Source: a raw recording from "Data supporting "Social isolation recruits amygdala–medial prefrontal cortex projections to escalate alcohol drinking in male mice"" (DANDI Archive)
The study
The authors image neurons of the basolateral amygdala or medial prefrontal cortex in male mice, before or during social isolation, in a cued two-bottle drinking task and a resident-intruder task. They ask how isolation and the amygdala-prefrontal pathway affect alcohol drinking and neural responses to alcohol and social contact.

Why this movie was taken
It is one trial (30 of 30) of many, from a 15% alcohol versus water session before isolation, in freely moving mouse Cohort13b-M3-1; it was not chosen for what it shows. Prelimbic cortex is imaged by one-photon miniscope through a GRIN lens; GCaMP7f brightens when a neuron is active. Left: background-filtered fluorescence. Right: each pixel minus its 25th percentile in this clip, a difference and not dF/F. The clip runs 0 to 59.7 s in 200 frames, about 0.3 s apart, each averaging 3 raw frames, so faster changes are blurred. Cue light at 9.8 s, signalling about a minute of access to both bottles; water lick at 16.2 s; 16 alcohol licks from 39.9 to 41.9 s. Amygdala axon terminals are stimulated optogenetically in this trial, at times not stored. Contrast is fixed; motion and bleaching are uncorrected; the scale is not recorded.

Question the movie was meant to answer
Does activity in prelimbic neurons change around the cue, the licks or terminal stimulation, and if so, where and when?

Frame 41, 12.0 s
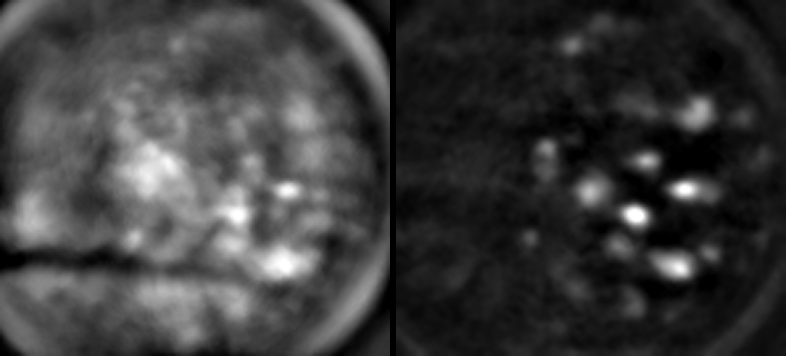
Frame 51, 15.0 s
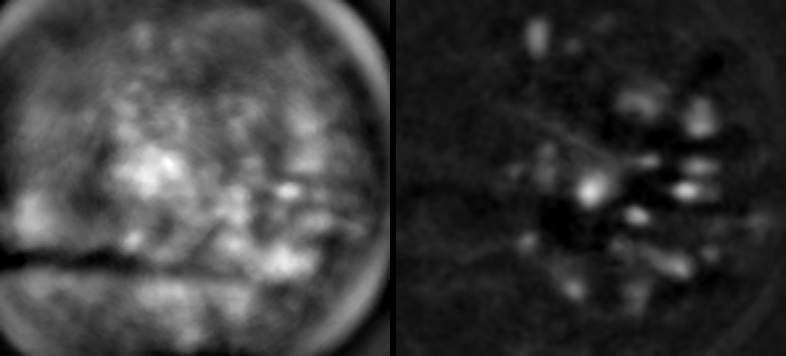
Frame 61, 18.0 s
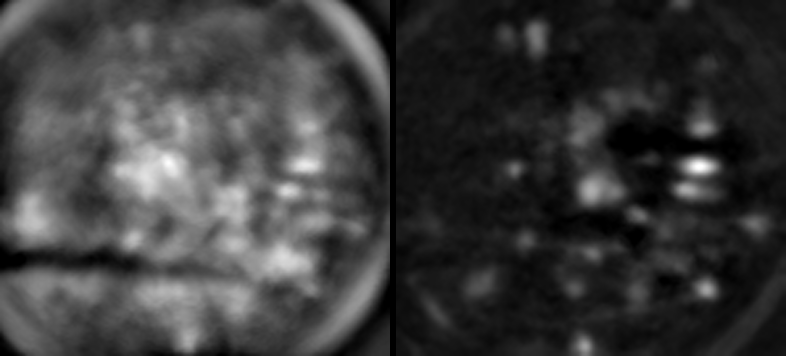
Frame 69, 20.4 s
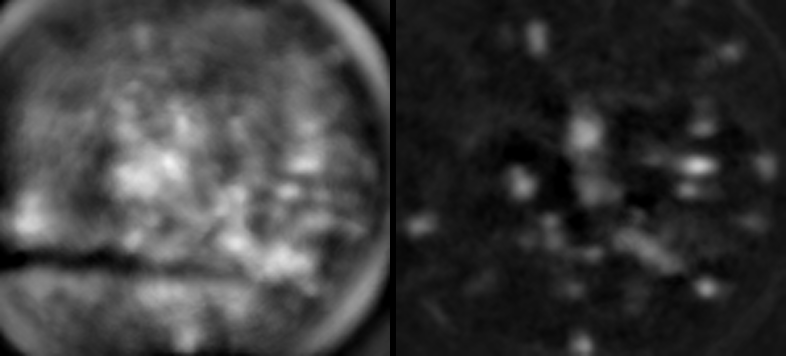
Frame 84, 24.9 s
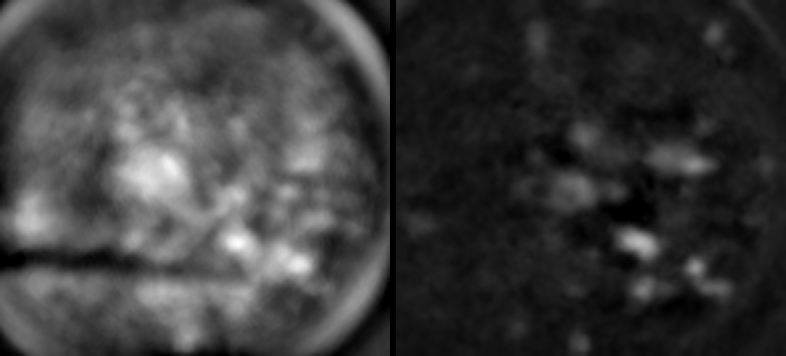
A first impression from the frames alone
Dark gaps often lie where the next strong neuron will fire. In the subtracted view, several dark gaps overlap the footprint of a neuron that becomes strongly active seconds later. The gap at 10.2-12 s is close to the lick-period neuron that rises by 15 s. The gap at 23.7-25.5 s is at the neuron that fires at 27.0 s. The compact, cell-sized gap at 27-29.7 s is at the vessel-side cell that ramps from 30.6 s. The dark patch at 45.3-45.9 s covers the site of the elongated cell that fires from 51 s. The earlier notes treated each gap alone as a filter shadow. A repeated trough-then-fire order would suggest lateral inhibition from active neighbours followed by release or rebound. The ordinary explanation is strong: pixels that vary most can fall furthest below their own 25th percentile, and the filter darkens tissue beside bright cells that fire in turn.

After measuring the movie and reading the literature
Dark gaps before firing are mostly filter shadows
Dark patches do appear where about a third of the time a prefrontal neuron lights up seconds later, but they behave mostly like shadows cast by bright neighbours through the background filter, and a given site is no darker before it fires than at other silent times.

The question is whether prelimbic neurons are first silenced by active neighbours and then fire on release. Two tests came out short. No synthetic movie matched both the number of gaps and their firing rates. And gap sites do fire next more than matched silent sites: 75 of 208 across four movies, about 55 expected. Unfiltered data could not be tested.

What is seen: the dark patches are real in the stored movie, with negligible motion. Two of four named cases hold: the vessel-side cell falls to about -6 and climbs to +37; the neuron firing near 27 s falls to about -6 and reaches +43, though it had also fired at 11 s. The elongated cell dips, but the darkest point lies 9 px away; the lick-period case is misplaced. Overall 28 of 76 gaps were followed and 7 preceded by firing.

The darkness follows the neighbours. When a cell lights up, pixels 11-16 px away fall by 4-6% of its rise while the frame mean hardly moves, as a nearly zero-sum filter does; a ring is present in six of six movies. Tissue without active cells darkens about as much as cell-bearing tissue, four of four movies. Sources fitted only to bright pixels predict held-out pixels with r=0.55-0.71, best at zero lag in four of four, although the averaged ring bottoms 0.3-0.6 s after the cell and the rescaled model gives only half the mean depth.

Rebound makes sharper predictions, and they fail. Silent cells beside a newly active cell are no more likely to fire next than distant ones (0.29 versus 0.29 here, near-equal in three others), and those that will fire dip no more. At the same site, silent moments before firing are no darker than other silent moments: 46 of 98 sites were lower. The before/after asymmetry is likely slow indicator decay plus the percentile baseline, an inference partly backed by one surrogate without added surround (0.30 versus 0.19).

Processing could have produced this: the archived spatial filtering and the 25th-percentile subtraction are both implicated; frame averaging is not expected to make dark rings. The filter itself is inferred from the pixels. A weak true surround, known from photostimulation in other cortical areas, could hide beneath.

The source paper does not discuss this in the passages read. It keeps negative CNMF-E transients; whether shadows enter those traces was not tested. The nearest paper, CNMF-E, already warns that spatial filtering distorts footprints. Verdict: mainly a processing shadow, about 85% likely, for the four prelimbic clips counted.

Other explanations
1. Lateral inhibition followed by release or rebound (about 5%). For: dark precedes bright more than the reverse in 4 of 4 prelimbic movies; gap sites fire next more than matched silent sites in 4 of 4 (75 of 208 versus about 55 expected); in 4 of 4 movies ring pixels that will fire are slightly lower in absolute level (-0.12 to -0.35 raw, about 0.7-2.1 SE each). Against: silent cell pixels beside a newly active cell are no more likely to fire in the next 10 s than far ones (0.29/0.29, 0.35/0.35, 0.33/0.30, 0.27/0.26), and those that will fire dip no more (paired difference +0.011 to +0.023 of the event, the wrong sign). Within the same site, silent moments before firing are no darker than other silent moments: 46 of 98 sites lower, mean differences -0.07+-0.19, 0.10+-0.28, 0.07+-0.27, -0.07+-0.30. Quiet pixels dip similarly.

2. Baseline and decay alone, without shadow (about 5% as sole cause; a likely contributor). For: a surrogate with no added surround gave next/previous 0.30/0.19. Against: it does not explain the zero-lag match to neighbours.

3. Real inhibition without rebound (about 5% as the main cause). A uniform inhibitory surround is confounded with the filter; the similar dip in quiet pixels and the constant frame mean argue against it.

4. Motion, duplicates, saturation: excluded.

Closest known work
Nearest: PMC5871355 (CNMF-E; passages opened). Same: one-photon data; it notes that spatial filtering distorts neuron shapes and so fits footprints on raw movie data. Differs: no trough-then-fire order in the passages read. What is left as new is only the measured size of the shadow in this dataset.
PMC9205633 (Minian; passages opened): background removal and the effect of window size on apparent signal; morphological opening, no dark ring in the passages read.
PMC11905346 (Khoury 2025; passages opened): a real suppressive surround around single photostimulated neurons in auditory and parietal cortex. Differs: driven cells, other areas, no rebound order in the passages read.
PMC7604497 (perturbome theory; passages opened): models feature-specific suppression between excitatory neurons; theory only.

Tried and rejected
Per-frame NNLS on a full source grid ran out of time at frame 17, so its output was discarded. A first FISTA deconvolution returned nothing and was replaced by a faster one. Three shift surrogates: point sources and truncated-positive regions gave too few gaps, the latter needing a surround 1.5 times zero-sum to near the counts, and truncation removes the baseline effect; shifted deconvolved sources gave too many gaps. None is a calibrated null, so the first reader's own refutation test (same overlap in synthetic data) was not met. Tests that do not need surrogates were used instead. Not possible here: unfiltered raw dF/F, all 30 trials, stimulation times, interneuron silencing.

